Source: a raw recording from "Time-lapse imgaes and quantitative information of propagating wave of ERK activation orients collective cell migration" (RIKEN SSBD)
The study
The authors film MDCK dog kidney epithelial cells to study how activity of the kinase ERK relates to collective cell migration. Other recordings in the collection cover a circular micropattern, myosin light chain co-imaging and light-driven ERK activation.

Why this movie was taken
It is the inhibitor half of a pair; the other movie is a DMSO vehicle control. The archive labels these cells as treated with an inhibitor of the metalloprotease ADAM10; compound, dose and time of addition are unknown. Live cells in a sheet with cell-free gaps express EKAREV-NLS, a nuclear FRET biosensor of ERK activity, imaged by epifluorescence. Colour is the ratio in nuclei (inferred FRET/CFP): blue is low (0.68 or less), through cyan, green and yellow to red, high (1.34 or more), on the same fixed scale as the DMSO movie. Background was masked, so black is both cytoplasm and cell-free surface. Touching nuclei can merge, debris can pass the mask and outlines can flicker. The field jumps a few pixels over the first three frames (uncorrected imaging shift). 64 frames, 2 min apart (archive-listed), 0 to 126 min; 0.87 µm per pixel, field about 670 µm wide; no printed clock.

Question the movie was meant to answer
How does nuclear ERK activity vary between cells and over time in the sheet under ADAM10 inhibitor, for comparison with DMSO?

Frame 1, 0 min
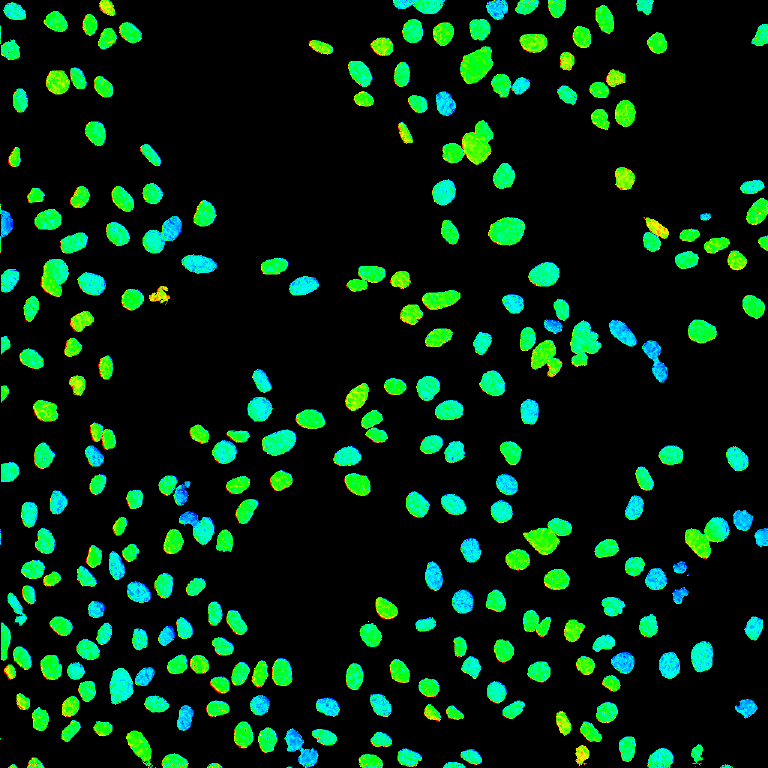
These MDCK cells form an epithelial sheet that has not closed, with groups and strands of cells around cell-free gaps. Each nucleus carries EKAREV-NLS, which ERK phosphorylates and phosphatases reset, so its FRET/CFP ratio reports the balance between the two within minutes. In MDCK and other epithelia, ERK activity can pass between neighbours: an active cell sheds EGFR ligands through surface metalloproteases such as ADAM17 and ADAM10, the ligand activates EGFR next door, and Ras-Raf-MEK-ERK signalling follows. Spreading and stretch can also feed this loop, and ERK in turn promotes contractility and migration. Labelled as ADAM10-inhibited, this sheet tests how much of that activity depends on this protease; the DMSO movie is needed to judge it.

At the start, ERK activity is mostly intermediate but differs from cell to cell. Many nuclei sit mid-scale, a scattered minority are low, and a few are moderately raised, often right beside low neighbours. Cells bordering gaps include both higher and lower ones, so no coherent band of activation marks the free edges. The inhibited sheet therefore still has a spread of ERK states, perhaps from basal growth-factor signalling or cell-cycle differences. One frame cannot separate stable differences from pulses, and the thin high or low nuclear rims probably reflect channel misalignment.

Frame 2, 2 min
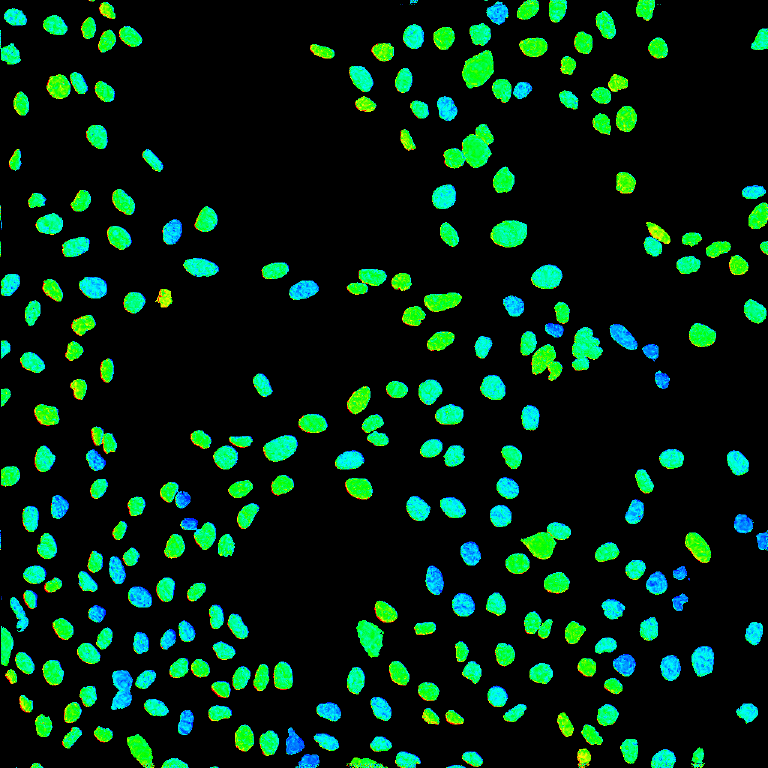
The cells largely keep their own ERK states over these two minutes. Most mid-range nuclei remain mid-range, and the low cells stay low beside more active neighbours, including those along the gaps. No cell switches sharply from low to high, and no activation passes into a neighbouring group. The mosaic therefore outlasts one sampling interval, as expected if each cell's kinase-phosphatase balance is changing slowly, though one step cannot rule out slower pulses.

The ratio slips by about 0.02 to 0.03 in low, mid-range and high cells alike. The vehicle-treated sheet shows the same first-step dip, so this is probably the disturbance that also makes the field jump, not ERK loss or an effect of ADAM10 inhibition.

Several smooth, round bodies vanish in the same step, some of them lying over or against other nuclei, which stay behind unharmed. They were most likely loosely attached, rounded cells swept away, since none condenses or fragments in place. One cell at the lower gap's right edge does change: its nuclear signal spreads into a larger, irregular body, as when the envelope breaks down at mitotic entry.

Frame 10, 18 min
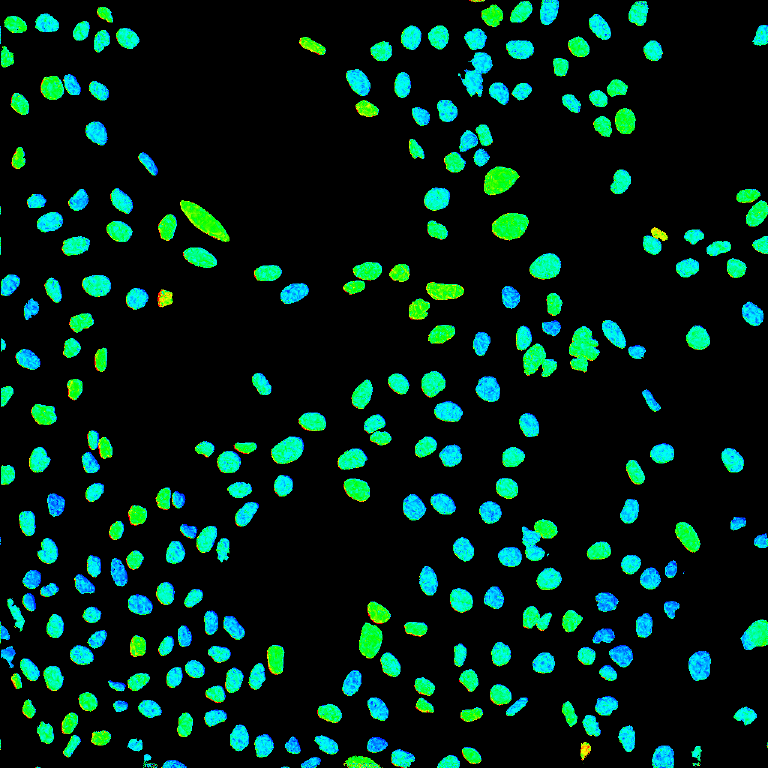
ERK activity drifts down across much of the sheet over these 16 minutes, mostly after about 10 min. Six in ten followed cells lose ratio and only about one in seven gains. Many mid-range nuclei, at gap edges and inside the groups, slide gradually toward the low range; cells all over the field fall together, with no travelling front. Weaker EGFR ligand release under ADAM10 inhibition could do this, but so could settling after handling. The vehicle-treated sheet does not decline over the same minutes, which fits an inhibitor effect, but it is a single field with its own history. The change is not uniform: several initially low cells climb to intermediate, including one near the upper-left gap and some beside the lower central gap, so cells still shift kinase-phosphatase balance independently.

Some cells are probably dividing. Enlarged, irregular mid-range bodies in the upper and lower-right groups resolve into paired, lower-reading nuclei, as expected when NLS sensor freed at envelope breakdown returns to daughters. Near the upper-left gap, another cell's signal expands into a long body. EKAREV can also be phosphorylated by mitotic CDK1, so these higher ratios need not mean ERK activation.

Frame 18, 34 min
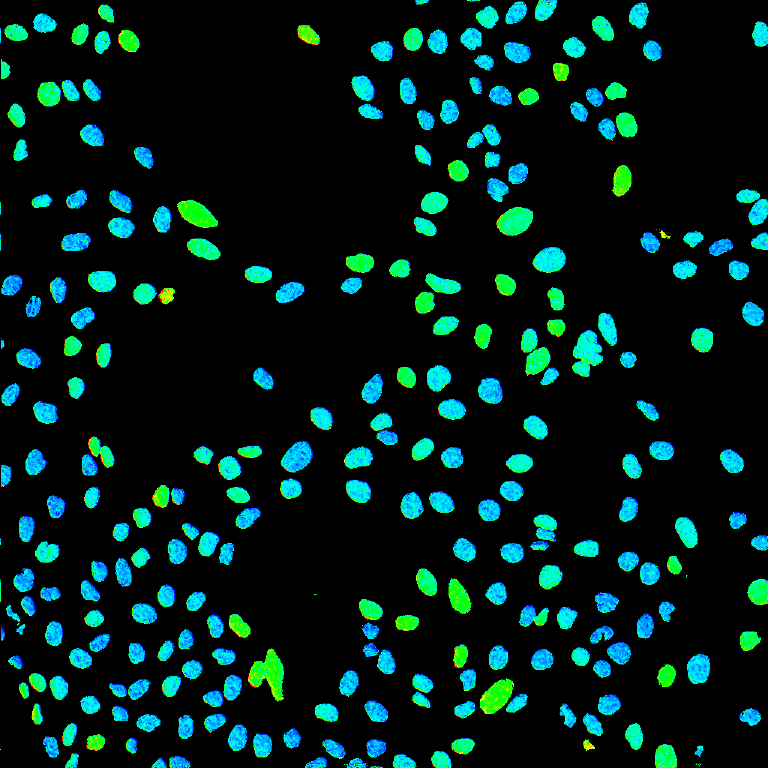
ERK activity drains further from most of the sheet and levels off from about 30 min, but some cells now pulse against that trend. By then more than half of the cells read low, including those bordering the central gaps, while a few low cells climb within about 4 to 8 minutes. On the right of the central strand, one cell rises by 28 min and a neighbour below it by 32 min, as the strand's most active cells decline. That short sequence could be ligand relay through a remaining protease such as ADAM17, or two coincident pulses; no broader wave follows. Beside the lower gap, one cell rises by about 22 to 24 min and stays active.

The bright cell next to it is a different case. Its nucleus breaks into an irregular patch at 26 to 28 min and spreads into an enlarged body by 32 min, as a cell entering mitosis would, so its raised ratio may reflect CDK1 rather than ligand passed from its neighbour. Two more cells near the lower gap expand abruptly in the same way.

Division also completes. The upper of two large nuclei in the central column widens and splits by 28 min into two low-reading daughters, and another pair forms beside the lower gap.

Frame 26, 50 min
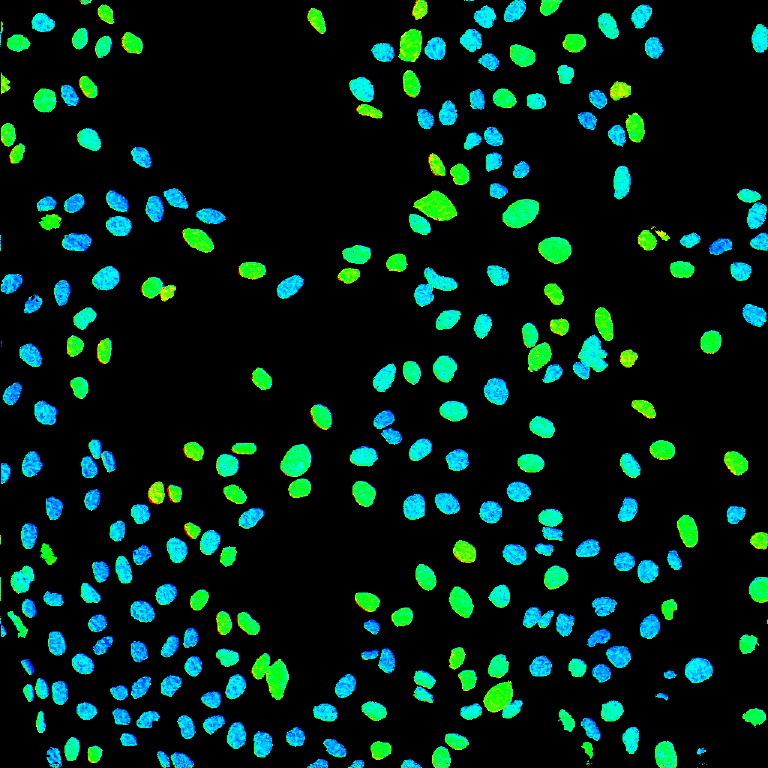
ERK activity now recovers in about a third of the cells, one cell or small group at a time. The earlier decline had been broad, with about seven in ten followed cells lower at 34 min than at 2 min, but its patchy reversal argues against a steady drift in the ratio. The new pulses favour thin strands and gap margins, so cells near a gap now read higher on average than interior ones (about 0.90 against 0.85). Most crowded lower-left cells stay low, as do some edge cells. Strand and margin cells may be more spread or stretched, or simply respond more strongly to ligand.

Right of the central strand, two cells rise by 40 to 42 min, then several to their left by 48 to 50 min, while other strand cells fall. This is a possible local relay under the inhibitor, perhaps through residual ADAM10 or another sheddase, but not a sheet-wide wave.

Beside the upper-left gap, a long mid-range cell falls in ratio by 40 min and splits into two low daughters by 44 min, supporting the mitotic reading. On the left of the central strand, another nucleus's signal spreads into a large polygon from 40 min, probably as its envelope breaks down; its rise may reflect CDK1.

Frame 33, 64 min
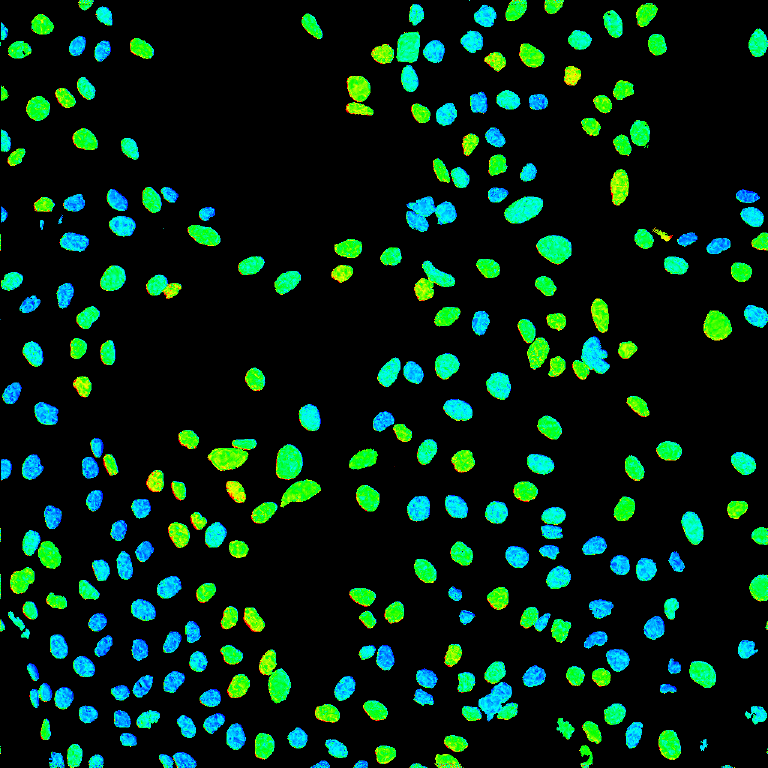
ERK activity keeps recovering, now strongly in the upper-right group. Two cells there are already active at 50 min; several low neighbours rise by about 56 min and the long cell below peaks near 60 min, while the lower of the starters fades. That order suits short-range ligand relay despite the inhibitor, though a shared stimulus with different delays would look similar. Pulses also end, as in the cell at the edge between the central gaps, which drops by 56 to 60 min. Most crowded lower-left cells stay low.

The polygonal cell in the central strand, raised since 40 min, falls by 60 min and is splitting into low-reading bodies by 64 min. Two cells in the lower centre also drop sharply, one splitting by 54 to 56 min. CDK1 inactivation at mitotic exit would explain these falls, so their earlier high ratios should not count as ERK pulses.

In the low pair right of the central gap, probably sisters, one rises from 54 min while the other stays low, so ERK can diverge between adjacent cells.

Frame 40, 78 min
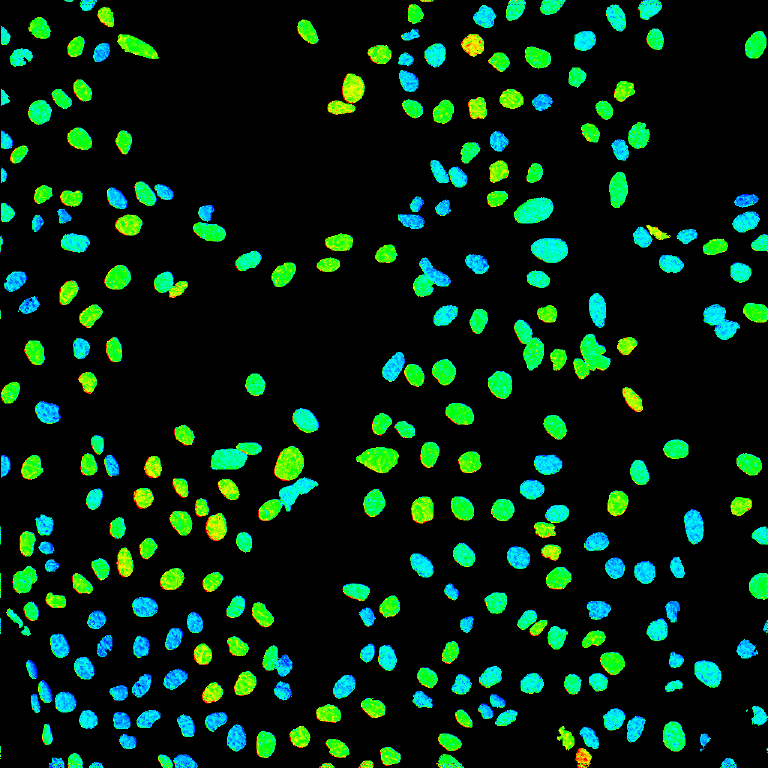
ERK activation now enters the upper part of the crowded lower-left group, so the low state there was not fixed by crowding. Cells beside the lower gap were already active at 64 min; by 72 min low neighbours brighten in ratio next to them, and by 76 to 78 min several deeper ones follow, while most cells further inward stay low. Right of the same gap, three cells in a row rise one after another toward the gap, by about 66, 68 and 76 to 78 min. These ordered rises strengthen the case for short-range relay despite the inhibitor, probably through another sheddase, residual ADAM10 or mechanical coupling. Meanwhile the upper-right group's long cell fades by 72 min, so activity there is transient.

The low member of the probable sister pair right of the central gap switches on by 68 to 70 min, about 12 min after its partner. The two cells differed in timing, not in a fixed ERK state.

Mitotic exits continue: a large nucleus at the lower gap's left edge falls by 68 min and splits by 72 min, and another, far right, becomes a low pair by 78 min. A cell at the gap's upper right expands from 66 to 68 min, probably entering mitosis, so its ratio may include CDK1 activity.

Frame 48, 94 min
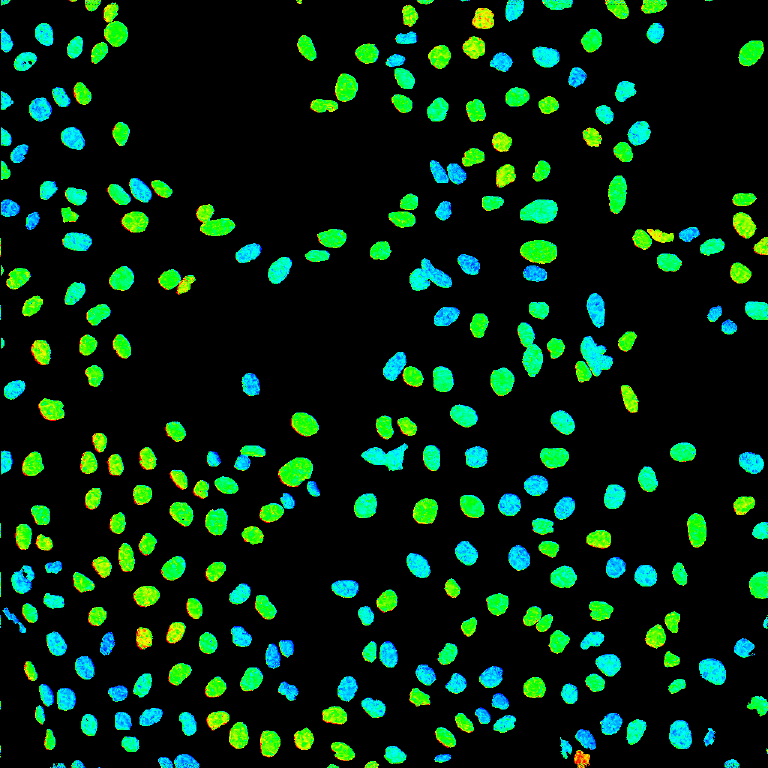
The crowded lower-left group now carries the clearest travelling ERK activation so far. Next to the cells that rose earlier, one low cell switches high by 84 min, neighbours farther from the gap climb from about 86 to 88 min, and the next ones read high by 92 min, while the deepest cells stay mostly low. Behind them, several earlier responders nearer the gap fade. This ordered rise and decay favours neighbour-to-neighbour relay over a shared stimulus: probably ligand released by another sheddase or residual ADAM10, with stretch possibly contributing, and feedback then shutting ERK down. Low cells on the far left and upper right also rise, so activation is not confined to this front.

The front runs away from the lower gap while the cells at that margin move into it; the gap's nucleus-free area has roughly halved since the start. MDCK sheets are known to migrate against their ERK waves (PMC6387119). Here the gap was already narrowing before the front appeared, so the wave alone cannot explain the movement.

Two enlarged cells beside the lower gap split into low pairs by about 84 min. Across the gap, the cell I suspected of entering mitosis at 66 to 68 min drops by 92 min and is dividing at 94 min, so its high ratio probably did include CDK1 activity.

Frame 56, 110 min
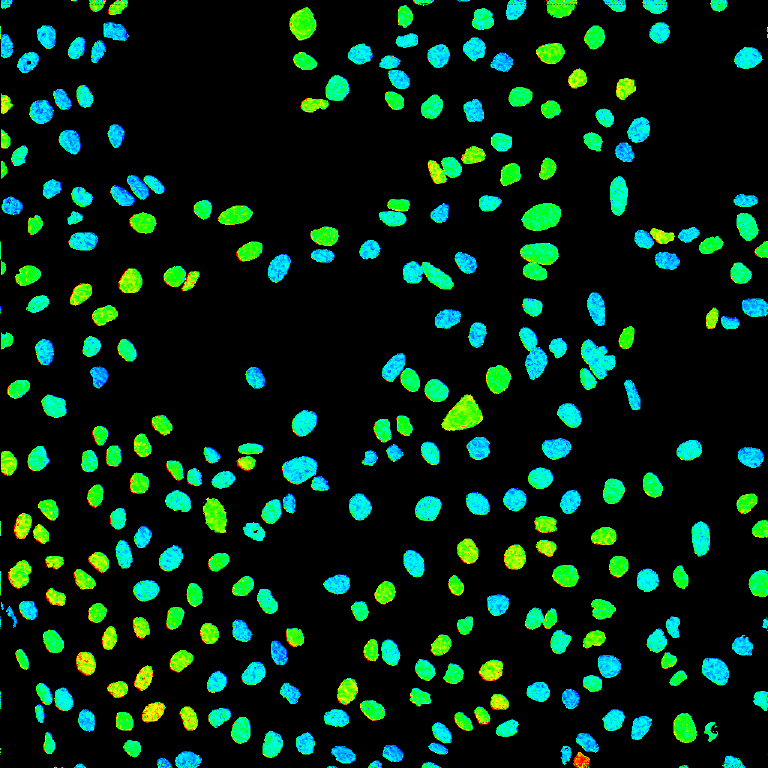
The travelling ERK activation now reaches the deepest cells of the crowded lower-left group. Beyond the earlier front, one low cell reads high by 100 min, and deeper and more leftward neighbours follow by 104 to 108 min, while many cells behind fade low. The active zone has moved a few cell rows rather than simply widening, as expected if each cell relays ligand and then shuts ERK down by feedback. From the gap margin to here, onset has advanced at roughly 4 to 6 µm/min, somewhat faster than the 2 µm/min given for waves in migrating MDCK sheets (PMC12377714), so the front is not obviously slowed. An active row along the bottom, now fading too, may have helped trigger the last cells.

Elsewhere the pattern turns over: gap-edge cells at upper left fall, and in the upper-right group activity shifts from faded cells to formerly low neighbours.

The dividing cell across the lower gap resolves into two low daughters by 96 min. In a young pair at the gap's left edge, one daughter rises by about 106 min while the other is still low, so low post-mitotic ERK can be brief. Two other cells expand abruptly by 108 to 110 min, probably entering mitosis, so CDK1 may raise their ratios.

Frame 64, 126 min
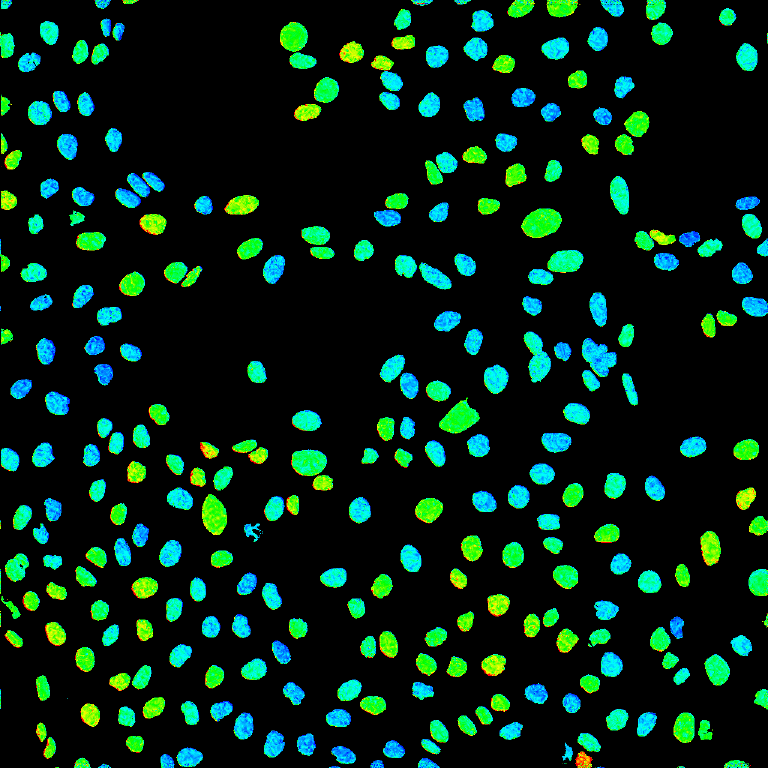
The travelling ERK activation in the lower-left group thins out but has not ended. About half of the cells there read high at 110 to 114 min and about a third at 126 min. Most front cells slide to mid-range or low, and several on the far left follow, but a few at the lower edge are still high. Several cells behind the front rise again from about 114 to 122 min, so inhibition after a pulse is local and temporary.

Activation restarts where the group meets the lower gap, largely in recently divided cells. The second daughter of the pair at the gap's left edge switches on by 116 min, about 10 min after its sister. In another pair there, one daughter rises by 116 min and the other by 122 to 124 min. Returning competence after mitosis, relay or a shared edge stimulus would each fit. Nearby, one nucleus has broken into a ragged remnant, perhaps a dying cell or a masking loss; its closest neighbours stay low, so it is not an obvious trigger. In the upper-right group, earlier active cells drop while low neighbours rise.

The margin cells have moved about 20 to 50 µm into the lower gap, leaving about a third of its original nucleus-free area, while cells deep in the group have barely moved.

The two suspected mitotic cells remain undivided, so their ratios stay ambiguous. Under the ADAM10 label, pulses, short-range spread and gap narrowing all persist.

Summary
In this MDCK sheet, each cell's kinase-phosphatase balance sets its EKAREV-NLS ratio, and activation can probably pass to neighbours through shed EGFR ligand or stretch. Under the ADAM10-inhibitor label, cells began with a mosaic of mostly intermediate ERK activity. Activity fell in about seven in ten followed cells, mostly between 10 and 30 min, although some were already pulsing, then recovered first in many strand and gap-margin cells by 50 to 64 min. From about 72 min, activation entered the crowded lower-left group from its margin with the lower gap. It advanced a few cell rows at roughly 4 to 6 µm/min, reaching the deepest cells by 104 to 110 min, while cells behind it switched off, probably through feedback. By 126 min it was thinning but not over, and cells behind it and near the gap were active again. Other groups pulsed on their own schedules. Throughout, margin cells moved into the lower gap, cutting its nucleus-free area to about a third. Cells also divided: some large, raised-ratio nuclei dropped and split into low pairs, so CDK1 probably contributed to some high readings.

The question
Largely answered for this field. Nuclear ERK activity stays heterogeneous and dynamic under the label. The mean ratio dips from about 0.94 to 0.86 near 34 min, returns to about 0.95 near 90 min and ends near 0.92. The DMSO sheet stays between 0.93 and 0.99 with no such dip, so the trough is the clearest difference. Later pulsing is not visibly weaker: cells tracked for most of the movie show about 0.66 rises per hour here and 0.58 in DMSO. Neighbours within 35 µm share their fluctuations at least as much (mean correlation 0.30 against 0.17, both above chance). ADAM10 therefore seems unnecessary for pulses or short-range spread, which fits ADAM17 as the sheddase known to be required for MDCK waves (PMC9573968). One field per condition, the unknown dose and the unknown time of addition leave open whether the early trough is an inhibitor effect, a handling response or chance. Mitotic cells were not fully excluded from these counts.

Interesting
1. The lower-left cells activate in order, inward from the gap margin (72 to 110 min), while margin cells move the opposite way, into the gap. Another sheddase, residual ADAM10 or mechanical coupling could carry this. The gap was already narrowing beforehand, so the wave is not the sole driver. I am confident of the order, not the cause. Tests: track the front with and without ADAM17 or EGFR inhibition or reduced contractility, and measure traction.

2. Several dividing cells read mid-range to high, then fall and yield low daughters, as in the central strand at 60 to 64 min. CDK1 phosphorylation of the sensor followed by mitotic exit fits; CDK1 is known to affect ERK reporters, including the standard translocation reporter (PMC7615346). I am confident of the sequence, moderately so of CDK1. Tests: a phosphorylation-dead sensor, an ERK reporter engineered against CDK1, and brief CDK1 or MEK inhibition.

3. Probable sisters switch ERK on one after the other: about 56 and 68 to 70 min right of the central gap, 106 and 116 min at the lower gap's left edge, and 116 and 122 to 124 min in another pair there. They differ in timing rather than in a lasting state, perhaps through unequal neighbour contact or inherited components, or because one daughter triggers the other. Confidence is moderate for the timing and low for the cause, from three pairs. Tests: track many sisters with membrane and EGFR markers, and compare their delays with those of unrelated neighbours.

